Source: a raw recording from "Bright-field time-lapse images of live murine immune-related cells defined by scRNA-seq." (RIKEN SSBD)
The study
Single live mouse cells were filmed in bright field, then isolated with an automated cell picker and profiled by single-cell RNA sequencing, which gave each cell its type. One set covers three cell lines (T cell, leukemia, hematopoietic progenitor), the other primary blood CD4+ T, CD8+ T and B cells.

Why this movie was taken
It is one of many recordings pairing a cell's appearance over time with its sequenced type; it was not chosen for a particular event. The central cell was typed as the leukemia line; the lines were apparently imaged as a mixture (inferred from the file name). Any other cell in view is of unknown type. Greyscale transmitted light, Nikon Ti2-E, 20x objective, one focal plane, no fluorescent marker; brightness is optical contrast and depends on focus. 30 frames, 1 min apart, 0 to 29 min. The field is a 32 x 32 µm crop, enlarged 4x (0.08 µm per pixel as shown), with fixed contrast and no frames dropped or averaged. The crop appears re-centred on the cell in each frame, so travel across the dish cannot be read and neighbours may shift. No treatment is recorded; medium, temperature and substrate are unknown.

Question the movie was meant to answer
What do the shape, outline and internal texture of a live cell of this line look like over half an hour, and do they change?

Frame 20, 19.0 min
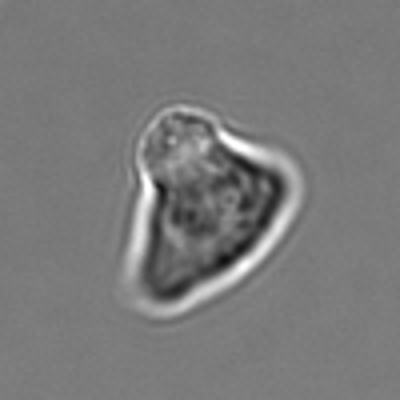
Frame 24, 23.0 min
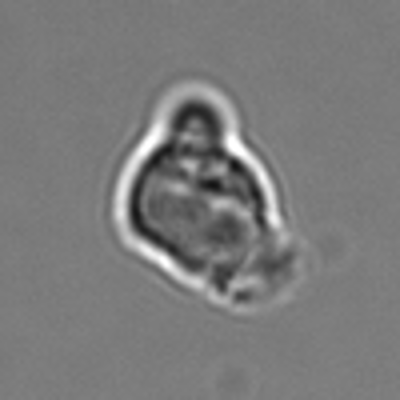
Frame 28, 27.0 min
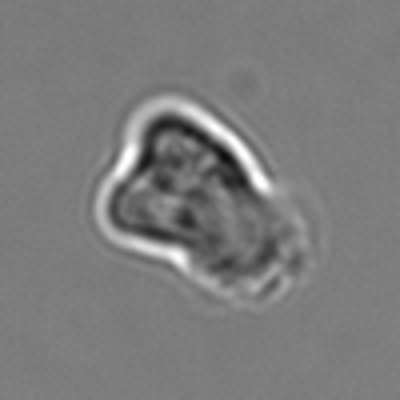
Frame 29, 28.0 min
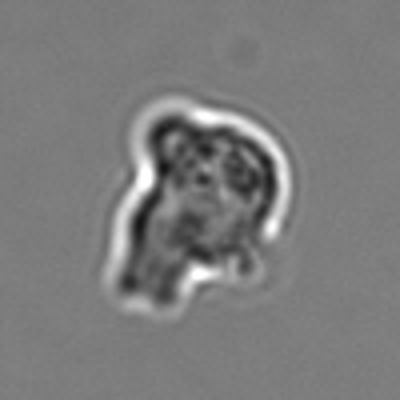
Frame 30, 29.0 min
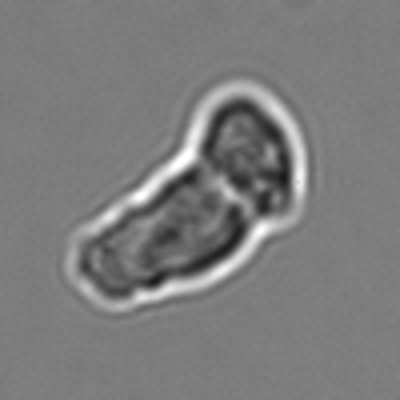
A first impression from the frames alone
A large, mottled rear compartment appears behind a refractile band in the final frame. At 29 min a waist and bright band separate a lobe about 9 by 6 µm from the front body. Earlier knobs were smaller and usually smooth, whereas this lobe is mottled with dense contents beside the band, so calling it the same knob enlarged is incomplete. A contracted ring ahead of a trapped nucleus or organelles, a fold, late division or a second cell could explain it. The modest area change favours one cell, but a second cell would mix two transcriptomes in one sample. The film ends before the structure resolves.

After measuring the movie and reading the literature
A crawling leukemia cell pinches and bends briefly
In one picture, the last, the leukemia cell looks divided by a bright line, but its area, a gap in the line and a similar brief pinch in one sister cell suggest a single cell changing shape; its nucleus and the cause were not tested.

What could not be tested comes first: there is no DNA or membrane dye, no frame after 29 min and no doublet score, and the lobe is seen in 1 of 30 frames of one cell.

In that frame the crawling cell becomes long and bent, and a bright line separates an upper-right lobe from a longer lower-left part. The line is real (184 over a background of 124, about 1 µm wide), but it is not a closed wall. One can pass from lobe to body without meeting anything brighter than 10.5 levels below background. Between this cell and a separate neighbour, all 3 available frames require 27 to 62 levels above background. That neighbour touches only loosely, so a tightly pressed pair is not strictly controlled. The line is also a stronger barrier than the two knobs tested in this cell (-20 and -17), so something more than a knob is present.

The outline hardly narrows (8.8 µm at the line, 8.5 in the body, up to 9.8 in the lobe), and mottling is equal on both sides. The final area, 153 µm2, is the largest of frames 4-30, but lies within 160 ± 18 predicted from the cell's length, an extrapolation. The last-minute gain of about 14 µm2 is ordinary: 13 of 26 steps were as large or larger. A newly attached 56 µm2 lobe would have added more, and no cell approaches in frames 28-29. Division is unlikely given continuous crawling, no rounding and unequal parts.

Frame 29 shows a broad mottled mass above and a new protrusion at lower left. By eye, these become lobe and front. The reader is then right that this is not just the old knob.

One of 3 other leukemia movies (plate13_85) has a sharper two-lobed frame that is single-tapered a minute later, with area 122 then 121 µm2. None was seen in one T cell and one progenitor movie, each sampled at 16 frames; this supports no claim about cell types.

Could processing cause it? There is no averaging or frame dropping. Fourfold bicubic enlargement cannot invent a 1 µm band, about three original pixels, but smooths it and may hide a thinner gap or wall. Projection of a 3D cell in one focal plane can turn a fold into a band, and one-minute sampling and the film's end hide its course. Re-centring removes travel, so front and rear are inferred.

I hold one cell in a transient shape change at about 90%, with fold and contraction unresolved. The nearest opened paper is PMC9763939 on amoeboid leukemia cells with uropods. What remains new is one unlabelled frame with one counterpart; the record says nothing of it.

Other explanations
1) Contractile ring with nucleus or organelles held behind it (ring about 0.4, trapped nucleus about 0.1). For: notch on both sides, straight band, hourglass in 1 of 3 other leukemia movies. Against: hardly any narrowing, equal mottling on both sides, no tracked ring. Needs DNA and myosin labels: cannot be run.
2) Second cell attached (about 0.05). For: a neighbour was within reach in frames 1-3, another cell edge appears in frame 16, largest area in frame 30. Against: nothing approaching in frames 28-29; area gain about 14 µm2 while the lobe is 56; barrier -10.5 against +27 to +62 for two cells. Tight-doublet control and doublet score: not available.
3) Late division (about 0.02). Against: no rounding or plate, crawling throughout, unequal parts. Cell-cycle score unavailable.
4) Old knob enlarged (about 0.05 within one cell). Against: frame 28-29 knob is a small upper-left bump beside a much broader mottled mass.
5) Optical or processing artefact (under 0.03 for the band itself). Brightness is refraction, so the band is not proof of a wall; see full report.

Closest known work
Nearest opened: PMC9763939 (passages): live imaging of confined B-cell leukemia/lymphoma lines, polarized amoeboid cells with pronounced uropods and vesicles gathered in the uropod. Same: leukemia cell, amoeboid polarity, rear compartment with contents. Differs: human, confined, labelled; no transient bright band in the passages read. Left as new: only the one-frame band and lobe in an unlabelled mouse leukemia cell, with one counterpart.
PMC12148041 (opened, passages): actomyosin waves travelling to the rear deform swimming Drosophila fat body cells. Same: transient contractile deformation of one cell. Differs: organism, cell type, in vivo, labelled actin.
PMC7010256 (opened, passages): CLL cells with leading edge and uropod, some polarized spontaneously. Same: leukemia polarity. Differs: static marker imaging, no waist.
PMC11068741 (not opened, abstract): confined monocytes with blebs and rear myosin contraction. Differs: channel confinement.
Searches aimed at constriction rings returned no match.

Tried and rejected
Distance-transform watershed did not split frame 30 but cut ordinary frames 4 and 22: no evidence either way on a neck. A long-ridge detector gave 4.7 µm for frame 30 and equal or longer ridges in many other frames, including round cells: it does not discriminate. Opening-residual knob size missed visible knobs and was dropped. First profile lines were misplaced and redone. Threshold/ring segmentation in a check failed to isolate lobes. A check returned nothing; rerun as 29. The first frame-1 contact scan used two rough lines and was replaced by the path test of a check, which separates two cells (3 of 3 above background) from the single-cell cases tried (3 of 3 below: frames 22, 24, 29).

